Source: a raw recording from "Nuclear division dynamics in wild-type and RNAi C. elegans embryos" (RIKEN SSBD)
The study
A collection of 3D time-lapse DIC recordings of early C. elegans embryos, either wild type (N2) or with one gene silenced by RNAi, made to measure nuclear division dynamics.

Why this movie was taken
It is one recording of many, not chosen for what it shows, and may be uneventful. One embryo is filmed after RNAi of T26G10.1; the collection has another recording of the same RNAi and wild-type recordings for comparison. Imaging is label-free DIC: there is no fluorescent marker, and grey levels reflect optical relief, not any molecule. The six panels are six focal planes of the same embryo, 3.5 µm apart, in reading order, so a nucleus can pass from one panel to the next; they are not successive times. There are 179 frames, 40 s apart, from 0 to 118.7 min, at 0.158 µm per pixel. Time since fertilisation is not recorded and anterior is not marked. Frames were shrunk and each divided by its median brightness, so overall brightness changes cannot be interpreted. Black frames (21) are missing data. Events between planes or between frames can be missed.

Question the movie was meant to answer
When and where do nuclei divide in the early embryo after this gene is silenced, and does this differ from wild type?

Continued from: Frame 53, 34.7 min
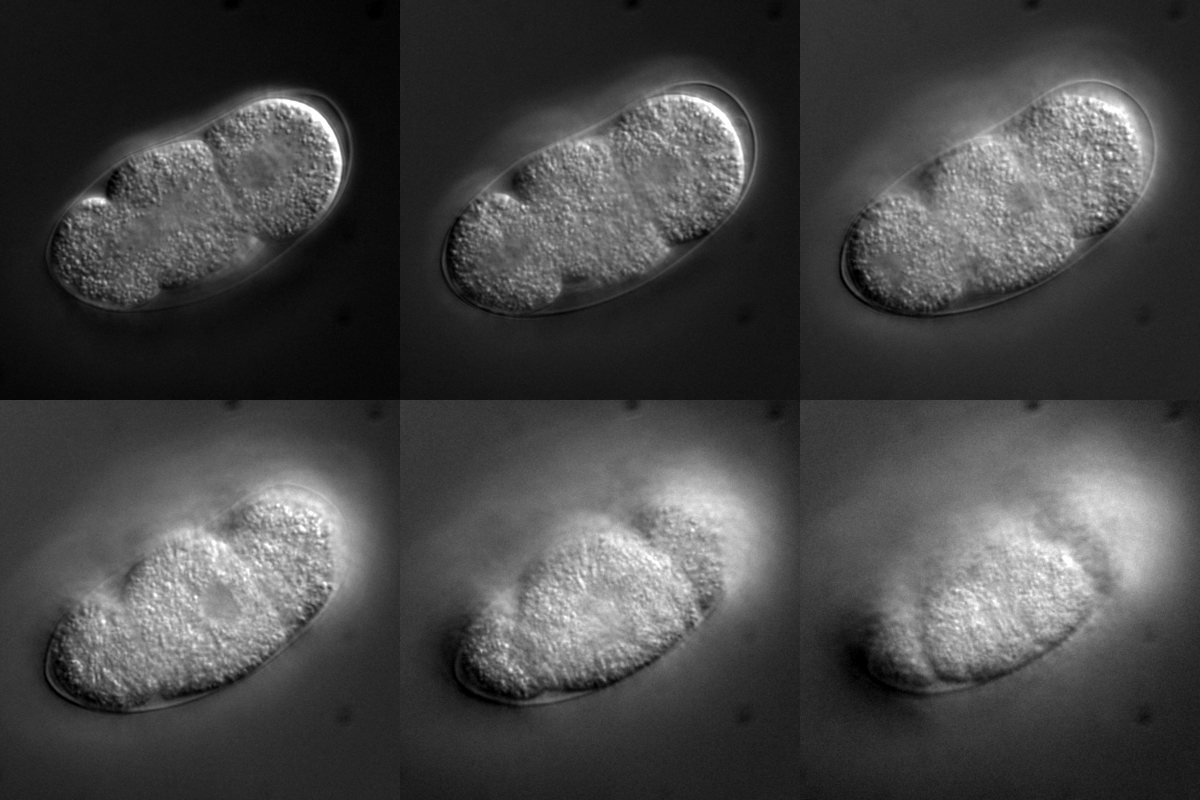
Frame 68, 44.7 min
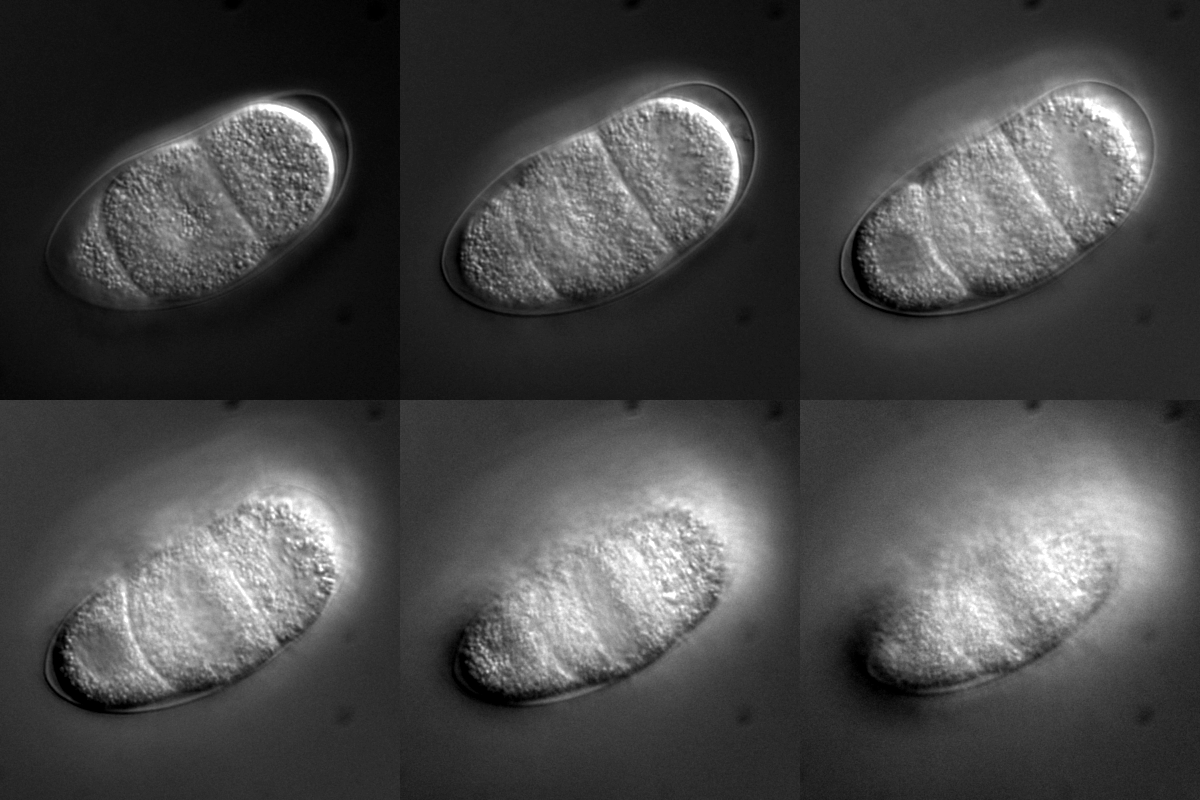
The embryo has completed its four-cell stage, and after an interphase ABa and ABp are probably entering their next mitosis together. P1's cytokinesis closes by 36.0 min, separating a small P2 from EMS. ABa's nucleus becomes large and sharply rounded at 40.0–41.3 min, then its outline softens into a broad granule-poor patch by 44.7 min, consistent with envelope breakdown. ABp's nucleus, in the deep planes, swells in step, stays distinct until about 42.7 min and then blurs into an elongated granule-poor zone by 44.0–44.7 min. EMS's nucleus re-forms by 36.7 min in the shallowest plane but is not clear after 40.0 min, so its state is uncertain. P2 still has a round nucleus, so it lags, as in wild type.

The cells also repack inside the shell: their outer clefts flatten and contacts lengthen, while P2 shrinks in the shallowest plane and its nucleus becomes clearest deeper. This probably brings P2 closer to ABp while it keeps its contact with EMS. In wild type, those contacts carry Notch signalling to ABp and Wnt signalling to EMS. No clear RNAi defect appears.

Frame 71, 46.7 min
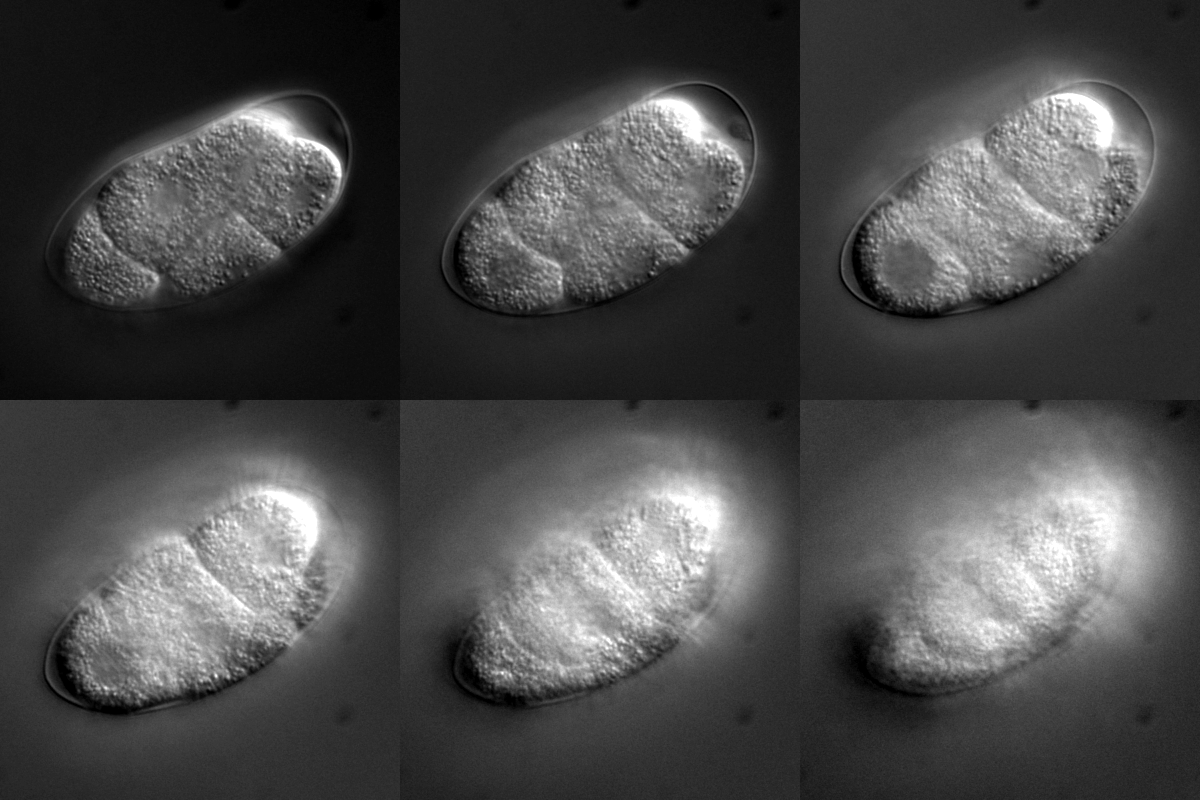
ABa is in cytokinesis and ABp is probably in anaphase or beginning cytokinesis, so the AB daughters lead the third round of division, as in wild type. ABa is smoothly domed until 45.3 min. By 46.0 min its anterior surface dents, and by 46.7 min an actomyosin furrow has probably carved that dent into a deep cleft between two lobes, one toward each flank. This confirms the mitotic entry inferred at 44.7 min. The left–right split expected for ABal and ABar fits the assignment of the deep side as dorsal. One lobe already lies further forward, perhaps the start of the chiral skew that normally places ABal anteriorly; image handedness is unknown.

ABp probably stretches left–right as well. Between 46.0 and 46.7 min a domed part of it pushes up along one flank into the shallow planes, while EMS is displaced toward the other flank. P2 spreads into shallower planes at the same time, with its nucleus now visible in the second, and its boundary fades from the deep planes as the elongating ABp presumably presses over it. No ABp furrow is resolved. P2 keeps its round nucleus, so it still lags. RNAi shows no obvious defect.

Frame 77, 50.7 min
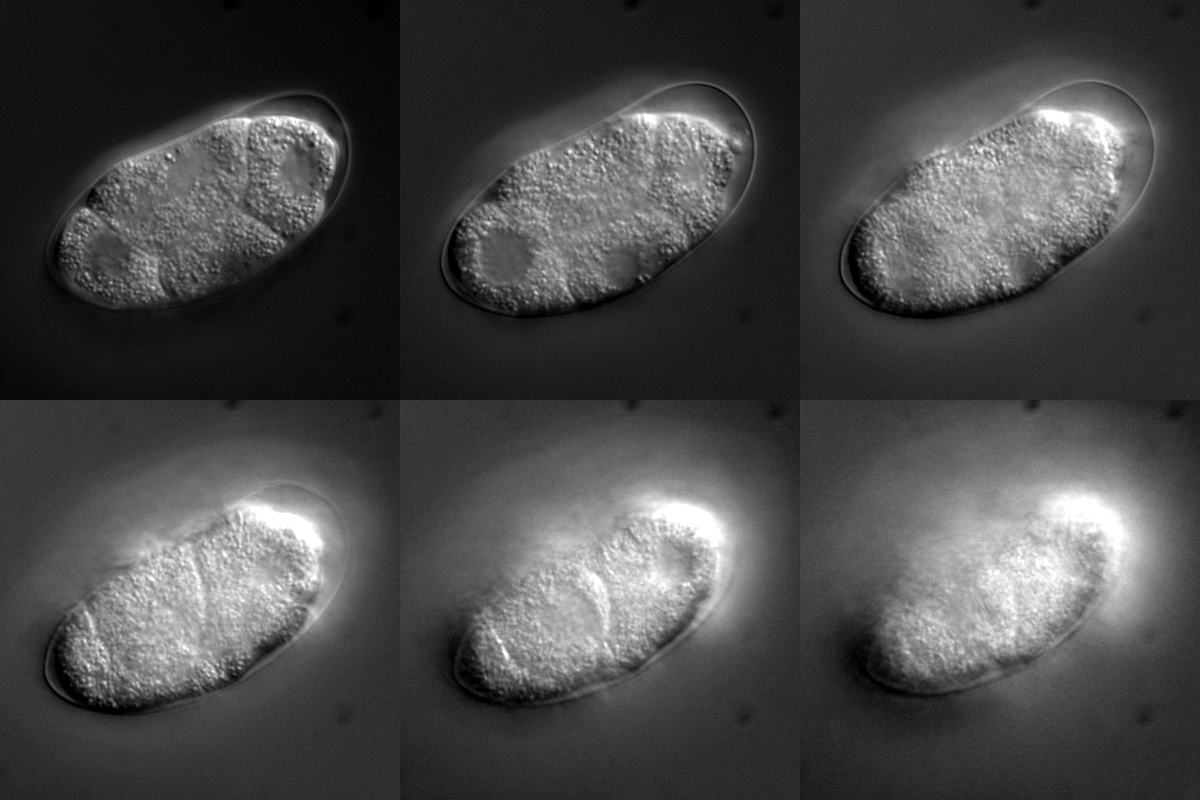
The AB daughters have probably completed the third round of division, bringing the embryo to six cells, and EMS is now probably entering mitosis. ABa's anterior cleft is smoothed over by 48.0 min, and its two daughters lie at different depths, with a re-formed nucleus clear in the shallow one by 48.0–49.3 min and in the deep one by 50.7 min. ABp's furrow was not resolved, but the domed flank cell seen pushing into the shallow planes holds a smooth nuclear clearing from 47.3 min, and a second rounded clearing appears deep by 50.7 min; these are probably ABpl and ABpr. That ABa and ABp divided nearly together is typical of wild type. The left–right axis is therefore tilted through depth, so the earlier deep-side-dorsal assignment is only approximate.

EMS, now toward the opposite flank, has a round nucleus at 47.3–49.3 min, which fades by 50.7 min to an irregular patch with faint streaks nearby, suggesting envelope breakdown. P2's nucleus stays large and round, so it lags last, as in wild type. RNAi shows no clear defect.

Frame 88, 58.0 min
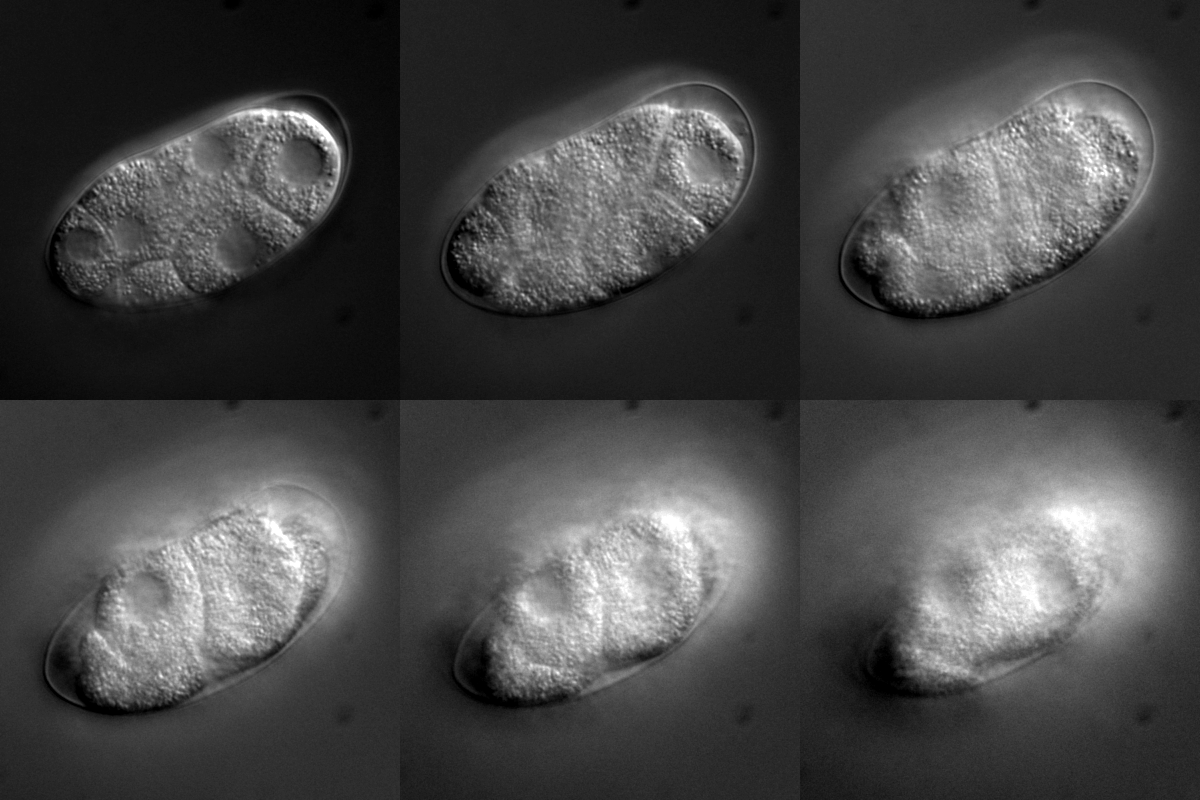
EMS has divided along the embryo's long axis, probably into anterior MS and posterior E, and P2 has then divided too, so the embryo reaches eight cells. A furrow dents EMS's outer flank in the shallowest plane at 52.0–53.3 min. A round nucleus re-forms in the presumed E as early as 52.7 min, and that of MS is clear by 58.0 min, confirming the mitosis inferred at 50.7 min. In wild type, Wnt and Src signals from P2 orient this spindle and specify E as gut.

P2's nucleus is large and round at 52.7 min and softens at 53.3–54.0 min, as expected at envelope breakdown. By 54.7–55.3 min two smooth clearings lie at different depths near the posterior tip, so P2 has probably split through the depth of the embryo. A small round cell with its own nucleus now caps the tip in the shallowest plane, probably P3; a larger cell with a nucleus lies deeper, probably C. Division roughly 3 min after EMS, and unequal, fits the germline lineage's asymmetric, delayed divisions.

Shallow ABa-daughter and ABp-daughter nuclei are still rounded and large, so the AB cells have not visibly re-entered mitosis. Division order still looks normal after RNAi.

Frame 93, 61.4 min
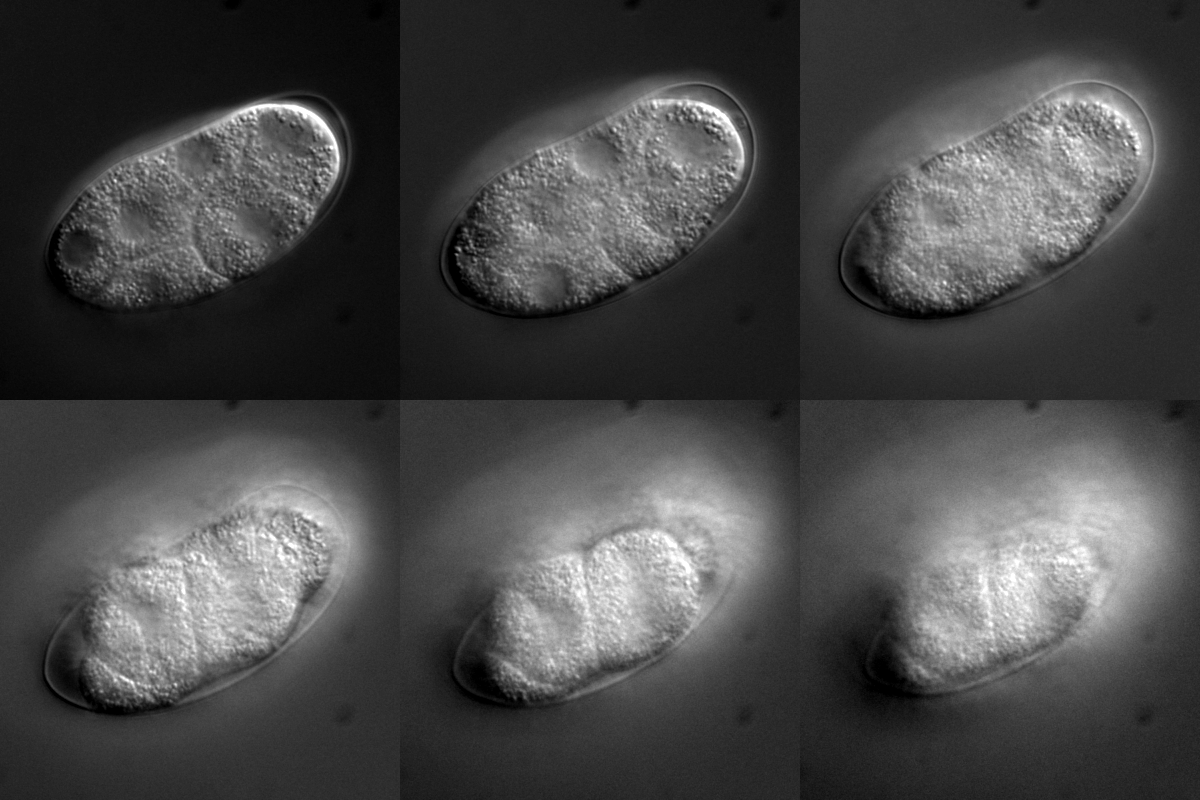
P2's daughters have settled into interphase in an eight-cell embryo, while the four AB granddaughters now seem to be entering their next mitosis. The small nucleus at the posterior tip persists, and a second round nucleus is clear by 60.7 min, slightly deeper in a neighbouring cell that spreads along one posterior flank. These are probably P3, at the tip, and C, which supports the P2 division inferred by 55.3 min.

The large anterior ABa-daughter nucleus loses its crisp outline and becomes a softer, broader clearing by 61.4 min, and the shallow ABp-daughter's nucleus blurs from 60.7 min. Of the two deep AB cells, the anterior one's nucleus becomes indistinct after 59.4 min, while the posterior one's remains discernible for longer. Both round up against each other, sharpening their cleft, as rising mitotic cortical tension would produce. Envelope breakdown is therefore probable, although drift through depth could contribute. MS and probable E retain clearings, consistent with longer cycles. P2 dividing before the AB cells matches wild-type order, so RNAi shows no clear defect.

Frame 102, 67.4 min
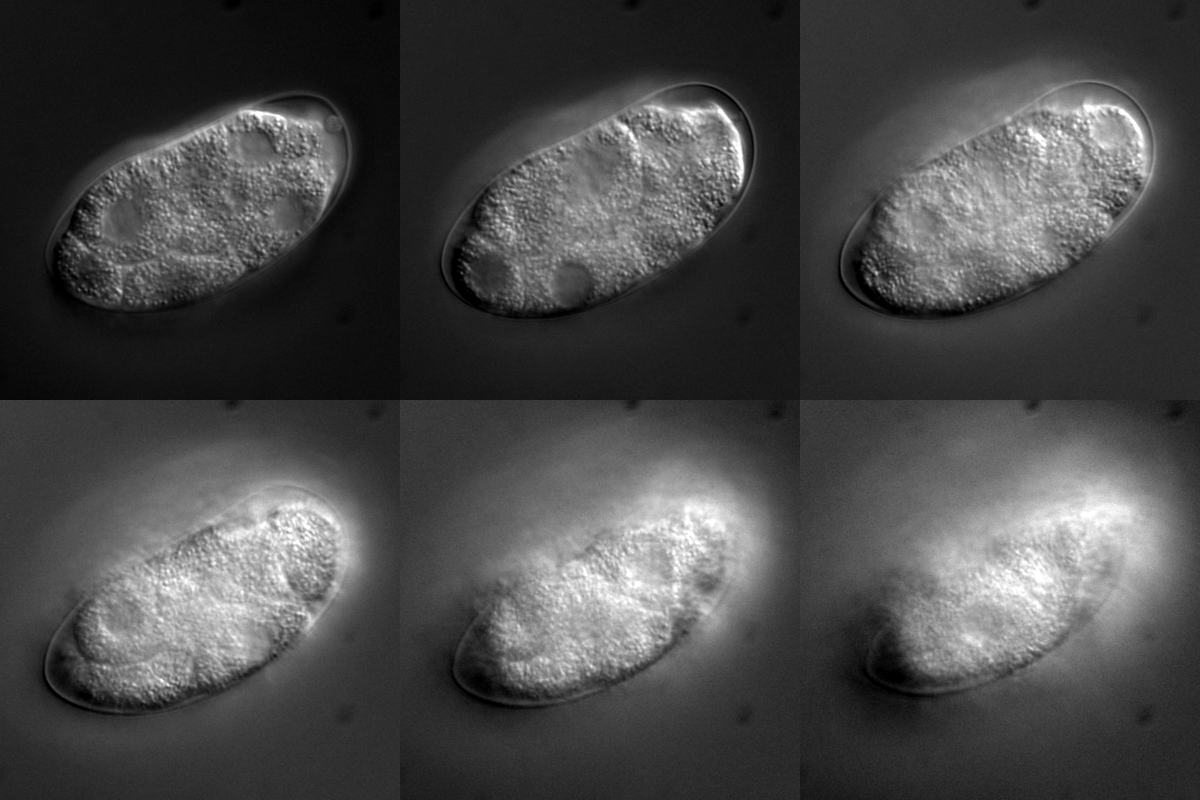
The four AB granddaughters have probably divided nearly together, bringing the embryo to about twelve cells and supporting the mitotic entry inferred at 61.4 min. The smooth anterior surface breaks into lobes by 63.4 min and a deep cleft persists through 65.4 min, while a sharp boundary sets off a small, rounded anterior cell in the fourth plane. The earlier cleft between the two deep cells is lost as they repartition. By 66.7–67.4 min, round nuclei appear in anterior cells at several depths and in a deep posterior cell, marking envelope re-formation, and the anterior clefts flatten as cortical tension presumably falls. Not every furrow is resolved, so the count is an inference.

The presumed P3 nucleus shifts deeper to lie level with C's; both remain round, in interphase. Probable E keeps a large, round nucleus, while that of presumed MS swells, then softens at 67.4 min, perhaps beginning mitosis. AB cells dividing ahead of MS and E is the wild-type order, so RNAi shows no clear defect.

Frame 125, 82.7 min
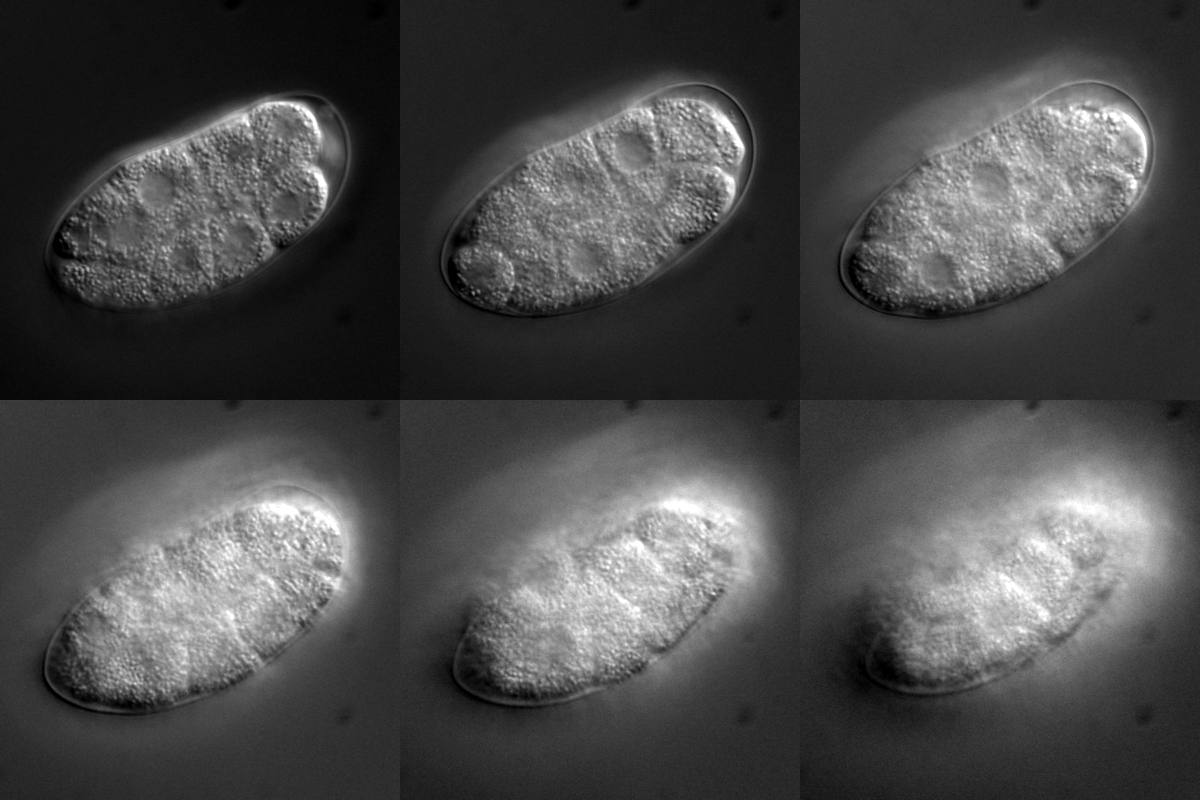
The embryo has moved well past twelve cells: MS, E and then C have divided, and the AB lineage is passing through its next nearly synchronous mitosis. MS's softened nucleus is lost by about 70 min, and a rounded cell with a new nucleus lies in its place by 72.7 min. E's large nucleus gives way at 69.4–70.0 min to an elongated granule-poor band, consistent with a spindle; at 71.4–72.7 min two clearings appear and a furrow cuts E's outer flank. These daughters are probably Ea and Ep, born about 20 min after E itself.

C's nucleus swells by 72.7 min, presumably through nuclear import before mitosis, and is lost by 74.7–75.4 min as C's boundary with P3 sharpens. By 76.0 min a smaller rounded cell bulges beside P3, and by 80.0 min it has a round nucleus, which fits a C daughter with a re-formed envelope.

Two shallow anterior cells lose their large nuclei at 80.0–80.7 min, and by 82.0–82.7 min lobes with smaller nuclear clearings stand in their place, with a deep cleft between them. This follows the last AB round by roughly 19 min. P3 becomes compact and round while its nuclear clearing shrinks and softens after 80.0 min, so it is probably entering mitosis. RNAi still shows no evident arrest or reordering.

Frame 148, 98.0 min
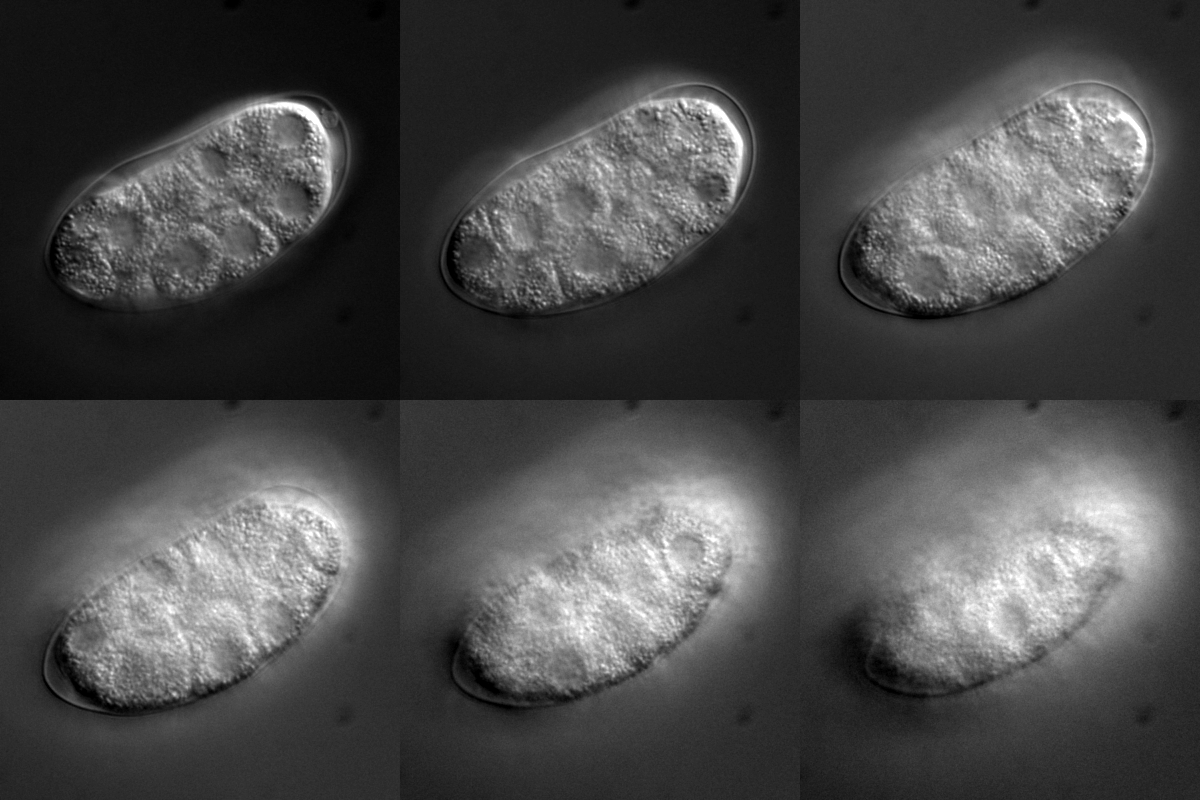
The AB lineage finishes its round of division and spends most of this interval in interphase, while the probable gut precursors Ea and Ep begin to leave the embryo's surface. Ea's nucleus is clearest in the shallowest plane until 86.0 min, equally clear in the first two planes around 88–90 min, and in the second from 92.7 min, an inward shift of about 3.5 µm. Ep stays shallow until about 95 min and is starting to follow by 98.0 min. Nuclei on the nearby flank sink less, so this is not simple drift. It fits wild-type gastrulation, which begins near the 26-cell stage when myosin enriched in the apical cortex of the two gut precursors drives apical constriction and internalisation (PMC10081768); the constriction itself is not resolved here.

In the deep planes clefts sharpen at 85.4 min and round nuclei appear by 88.0 min, so the deep AB cells divided close to their shallow relatives. The anterior cleft flattens by 90.7 min as mitotic tension presumably falls.

A large nucleus in the anterior half of the second plane softens and is lost by 92.7 min, followed by a dent in that flank at 93.4–94.0 min. It may belong to a dividing MS daughter.

P3's nuclear clearing stays small until 84.7 min; a crisp nucleus then reappears at 85.4 min beside a new lens-shaped cell at the tip, so P3 has probably divided into P4 and D. RNAi shows no evident arrest.

